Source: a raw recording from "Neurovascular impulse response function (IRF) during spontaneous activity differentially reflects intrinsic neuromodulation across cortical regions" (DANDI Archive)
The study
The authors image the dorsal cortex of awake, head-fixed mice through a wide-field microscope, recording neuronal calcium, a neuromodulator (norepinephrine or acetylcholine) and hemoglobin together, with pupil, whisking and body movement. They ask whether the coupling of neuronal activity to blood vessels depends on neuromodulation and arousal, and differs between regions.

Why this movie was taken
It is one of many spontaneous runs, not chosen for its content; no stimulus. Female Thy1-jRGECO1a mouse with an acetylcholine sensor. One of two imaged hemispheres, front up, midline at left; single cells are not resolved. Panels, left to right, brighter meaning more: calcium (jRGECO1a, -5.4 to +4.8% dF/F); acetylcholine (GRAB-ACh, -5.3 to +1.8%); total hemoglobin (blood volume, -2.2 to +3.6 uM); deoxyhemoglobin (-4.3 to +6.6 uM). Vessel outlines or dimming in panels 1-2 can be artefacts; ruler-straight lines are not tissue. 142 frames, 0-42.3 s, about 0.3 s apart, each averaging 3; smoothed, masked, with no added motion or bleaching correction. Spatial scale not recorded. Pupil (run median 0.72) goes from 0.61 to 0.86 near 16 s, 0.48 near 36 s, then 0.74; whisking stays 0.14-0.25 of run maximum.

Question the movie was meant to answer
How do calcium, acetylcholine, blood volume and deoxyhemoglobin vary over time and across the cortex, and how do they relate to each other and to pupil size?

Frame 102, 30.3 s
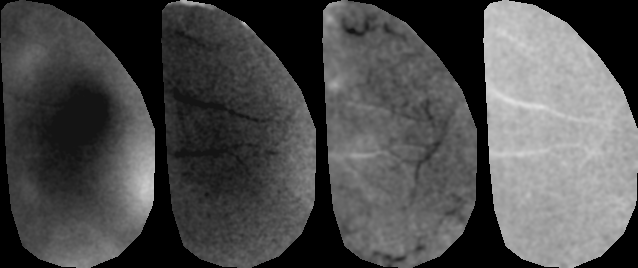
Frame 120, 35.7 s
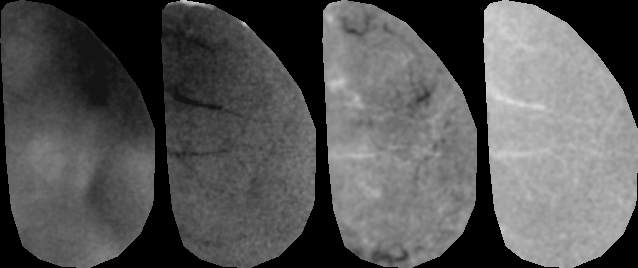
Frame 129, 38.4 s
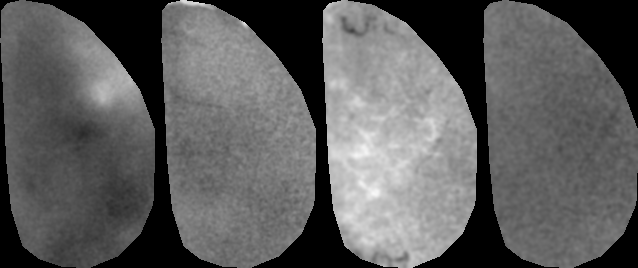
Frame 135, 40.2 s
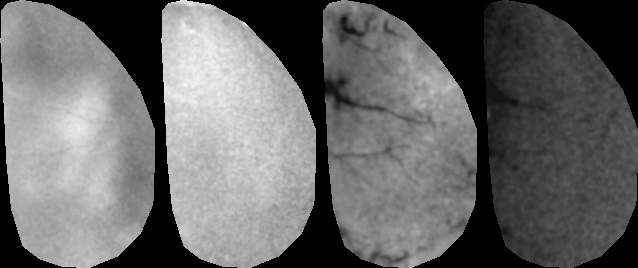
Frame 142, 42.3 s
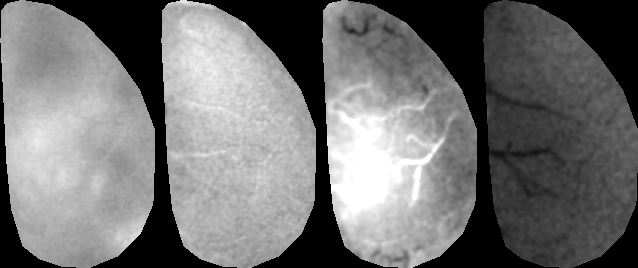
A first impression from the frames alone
Midline venous system abruptly loses blood about a second before arterial filling. Seen: at 40.2 s the medial veins become a dark branching tree in blood volume, and by 40.8 s a dense deficit sits where the anterior vein meets the midline, with a dark streak running forward along the midline. Deoxyhemoglobin is low in the same place. No earlier trough does this: those start in lateral arteries and raise venous deoxyhemoglobin. Known from other mice (PMC11931294, in the notes): midline veins lose blood at locomotion onset. Inference: venous outflow or compression makes room for the large inflow that follows; pressure change in the skull or brain movement in depth are rivals.

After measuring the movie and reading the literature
Midline brain veins empty before arteries fill
Once in this recording, as a quiet mouse's cortex suddenly became active, the large veins near the brain's midline lost blood for about a second before the arteries clearly filled, much as already published for mice that start to walk.

Two limits come first. Tested at every joint calcium and acetylcholine onset in six movies, the venous loss appears in 1 of 25, this event, and in 0 of 5 other movies. The body-movement trace, raw images, vein diameter and intracranial pressure that the mechanism needs are not available.

The event itself is plain. Near the end of the recording the pupil had begun to widen. Around 40 s calcium and acetylcholine rose together over much of the hemisphere. The two large medial veins then turned dark in blood volume, and a dense deficit formed where the anterior vein meets the midline, with a streak running forward. Total hemoglobin at the junction fell from 0.3 to -2.1 uM in two frames; its earlier minimum was -0.6. The anterior vein fell from 0.4 to -1.2 while its flanks stayed near 0.5. Vein minus flank reached -1.27 against an earlier minimum of -0.41. Arteries brightened clearly 0.6-1.2 s later, though their contrast began to creep up at the same time as the venous loss.

Movement does not explain most of it sideways: vein amplitude accounts for about 40% of the local pattern and shift for 11-14%, and there is one trough without a paired bright border. A small real movement did coincide, and movement in depth is untested. A fixed leak from deoxyhemoglobin is unlikely, because a second later deoxyhemoglobin is as low but total hemoglobin is high. Against simple emptying, oxyhemoglobin in the veins does not fall; clipping and rising oxygenation may hide it.

Weaker relatives exist. In this movie the junction dips at frames 81-85. In another mouse, rec_16123969, the picture looks similar at a calcium jump, but shift outweighs amplitude there and the flank falls as well, so I do not count it.

The pattern is known. Eyre and colleagues (PMC11931294) reported it over 2,343 locomotion events: draining and meningeal veins lose hemoglobin, then arteries fill, perhaps to save space. Dural constriction during running was reported earlier, although pial veins dilated there (PMC4181491). The first reader's interpretation restates that proposal; this clip supports the loss and the approximate order, not the purpose or the cause.

What remains new is small: one event with calcium and acetylcholine recorded at the same time and little whisking. Since 24 other activity onsets lack it, neural activity alone is not enough, and an unrecorded body movement may be the trigger. The record and abstract do not mention it; the full paper was not found.

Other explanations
1. Brain movement in depth or defocus during a twitch, about 25% as main cause. For: shift terms of 2.4-2.6 sd at frame 135, no repeat at 24 other onsets, and apparent loss confined to deoxyhemoglobin. Against: no paired bright border, amplitude dominates shift, lateral arteries do not darken. Lateral fits cannot test depth motion.
2. Spectral or path-length error from falling deoxyhemoglobin, about 7%. For: oxyhemoglobin does not fall. Against: equally low deoxyhemoglobin one second later with high total hemoglobin.
3. Fluorescence bleed into reflectance, about 3%. Against: the surge is broad, the deficit vein-shaped.
4. Skull or meningeal vessels overlying the cortex: plausible for the front loops and midline blob, compatible with the main explanation; not sufficient for the two long medial veins.
5. Active constriction against passive compression: not separable.

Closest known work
Nearest: PMC11931294 (opened; Eyre et al. 2025). 2,343 locomotion events in 40 awake mice: large draining veins near the sagittal sinus lose total hemoglobin before arteries rise; meningeal veins fall more and do not overshoot; 'space-saving' and pressure compression are proposed. Same: vessels, sign, order, time scale. Differs: triggered on running, no neural signal (their stated limitation); here one spontaneous event with low whisking, widening pupil, and calcium and acetylcholine recorded.
PMC4181491 (opened; Gao and Drew abstract): in running mice most dural vessels constrict (about 11%) while pial veins dilate. Supports dural but not pial loss.
Left as new: simultaneous calcium and acetylcholine for one event only.

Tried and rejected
General link to calcium/acetylcholine onsets: rejected as tested (1 of 25). The test does find the event visible by eye (z -3.9 at frame 135, the lowest of the run), but about 5% of windows in this movie pass by chance and 21% in rec_16123985; vein masks in other movies were automatic and cover only the medial part, so a loss confined to edges or front loops would be missed. My first claim of a clear repeat in rec_16123969 is withdrawn. Lateral shift as main cause: minority share. Fixed deoxyhemoglobin cross-talk: not supported. Spliced or duplicate frames: none.
Could processing have made it? Averaging three frames and smoothing blur timing (no finer than 0.3 s) but cannot draw a vein-shaped deficit. Clipping hides depth and distorts the oxy/deoxy split. The authors' conversion from reflectance could mislabel depth motion or path-length change as blood loss. The clip ends 1.2 s after the event and was drawn from the half of the run with most pupil change, so its frequency cannot be generalised. Widefield projection mixes dural and pial vessels.

